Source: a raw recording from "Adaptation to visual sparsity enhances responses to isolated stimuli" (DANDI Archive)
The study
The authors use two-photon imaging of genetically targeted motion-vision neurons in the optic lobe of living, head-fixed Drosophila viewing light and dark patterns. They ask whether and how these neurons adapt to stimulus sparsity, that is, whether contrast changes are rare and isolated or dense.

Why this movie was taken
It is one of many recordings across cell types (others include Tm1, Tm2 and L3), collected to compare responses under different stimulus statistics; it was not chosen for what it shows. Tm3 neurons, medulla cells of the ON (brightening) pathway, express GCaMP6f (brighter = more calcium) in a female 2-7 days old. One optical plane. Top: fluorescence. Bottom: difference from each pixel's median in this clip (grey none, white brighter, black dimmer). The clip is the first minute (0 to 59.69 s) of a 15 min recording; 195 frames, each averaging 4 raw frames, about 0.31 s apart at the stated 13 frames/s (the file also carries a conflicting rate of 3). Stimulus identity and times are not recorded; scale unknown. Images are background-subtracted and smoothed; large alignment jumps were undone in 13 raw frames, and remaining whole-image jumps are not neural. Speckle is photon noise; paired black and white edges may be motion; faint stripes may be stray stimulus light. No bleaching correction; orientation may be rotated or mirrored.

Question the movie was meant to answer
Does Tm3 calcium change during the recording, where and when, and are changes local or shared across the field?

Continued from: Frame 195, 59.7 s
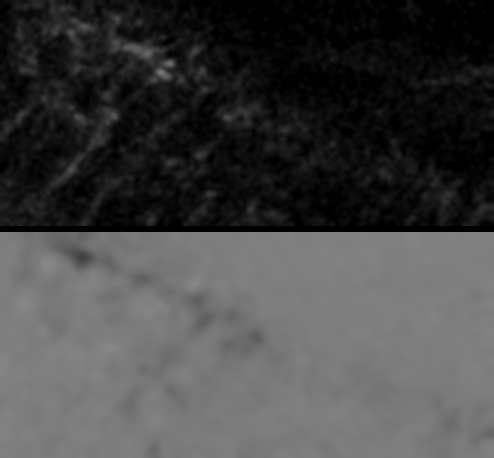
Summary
Tm3 neurons relay brightening through the medulla. From other work, light suppresses L1's glutamate release, which disinhibits Tm3 (PMC6845231); calcium enters and Tm3 excites targets such as T4 (PMC5435463). Neighbouring columns view neighbouring points, so calcium along the layer maps light across the eye.

GCaMP6f rises across most arbors at 0.3 s, as recording starts. From about 4 to 17 s it pulses across the layer every 2.0 s, clearest in the outer arbors (4.3, 6.3, 8.3, 10.5, 12.3, 14.5 and 16.5 s). The beat then stops and responses become local. Four waves follow: from band to outer arbors at 27.4–28.6 s, the reverse at 38.2–39.7 and 46.5–48.0 s, and the first direction again at 55.4–56.3 s. A weaker response moves along the band and back at 29.5–33.5 s. Descending neurites brighten with their arbors, so whole cells probably depolarize. Most columns lose 70% of their gain within about a second, and quiet spells follow. Repeated broad brightening, then moving bright edges, is the simplest cause.

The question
Yes for change, place and time; cause is inferred. Tm3 calcium clearly changes, in arbors and cross-layer neurites. Changes are shared during the two-second beat, local at 18.8–26.8 s and sequential during the waves. Opposite changes along one layer are hard to blame on focus or bleaching. In recordings from other flies, Tm1 and Tm2 also beat every 2 s until about 17–18 s, out of step with Tm3, and show sweeps at nearly the same times (about 28, 39, 46–48 and 56 s), which strongly suggests one shared stimulus programme if the recordings start alike. Another Tm3 recording follows a different schedule. The jump at 38.8 s hides the band, and focus shifts make lows such as 59.7 s unreliable. Without stimulus times the clip cannot show adaptation. A period of exactly about 2 s fits the 13 frames/s rate, on which all durations depend.

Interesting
1. Waves run both ways, crossing in about 0.9–1.5 s, and Tm2 cells in another fly sweep in the same alternating order. This suggests visual edges imposing the order, rather than activity spreading along a fixed circuit route. Order: high confidence; cause: moderate to high. Test with edges of known speed and direction, and in darkness.

2. The band's resting signal falls by more than half between about 3 and 16 s and then levels off, while pulses in the outer arbors keep their size. This could be settling after the recording starts, bleaching, focus drift or local adaptation. Low confidence in cause. Repeat with a calcium-insensitive marker and an early unstimulated period.

3. Shared pulses give way to local and travelling responses after about 17 s. Because the beat ends at the same time in Tm1, Tm2 and L3 recordings, a change of stimulus is much likelier than Tm3 becoming more selective. Moderate to high confidence; align with the stimulus log.

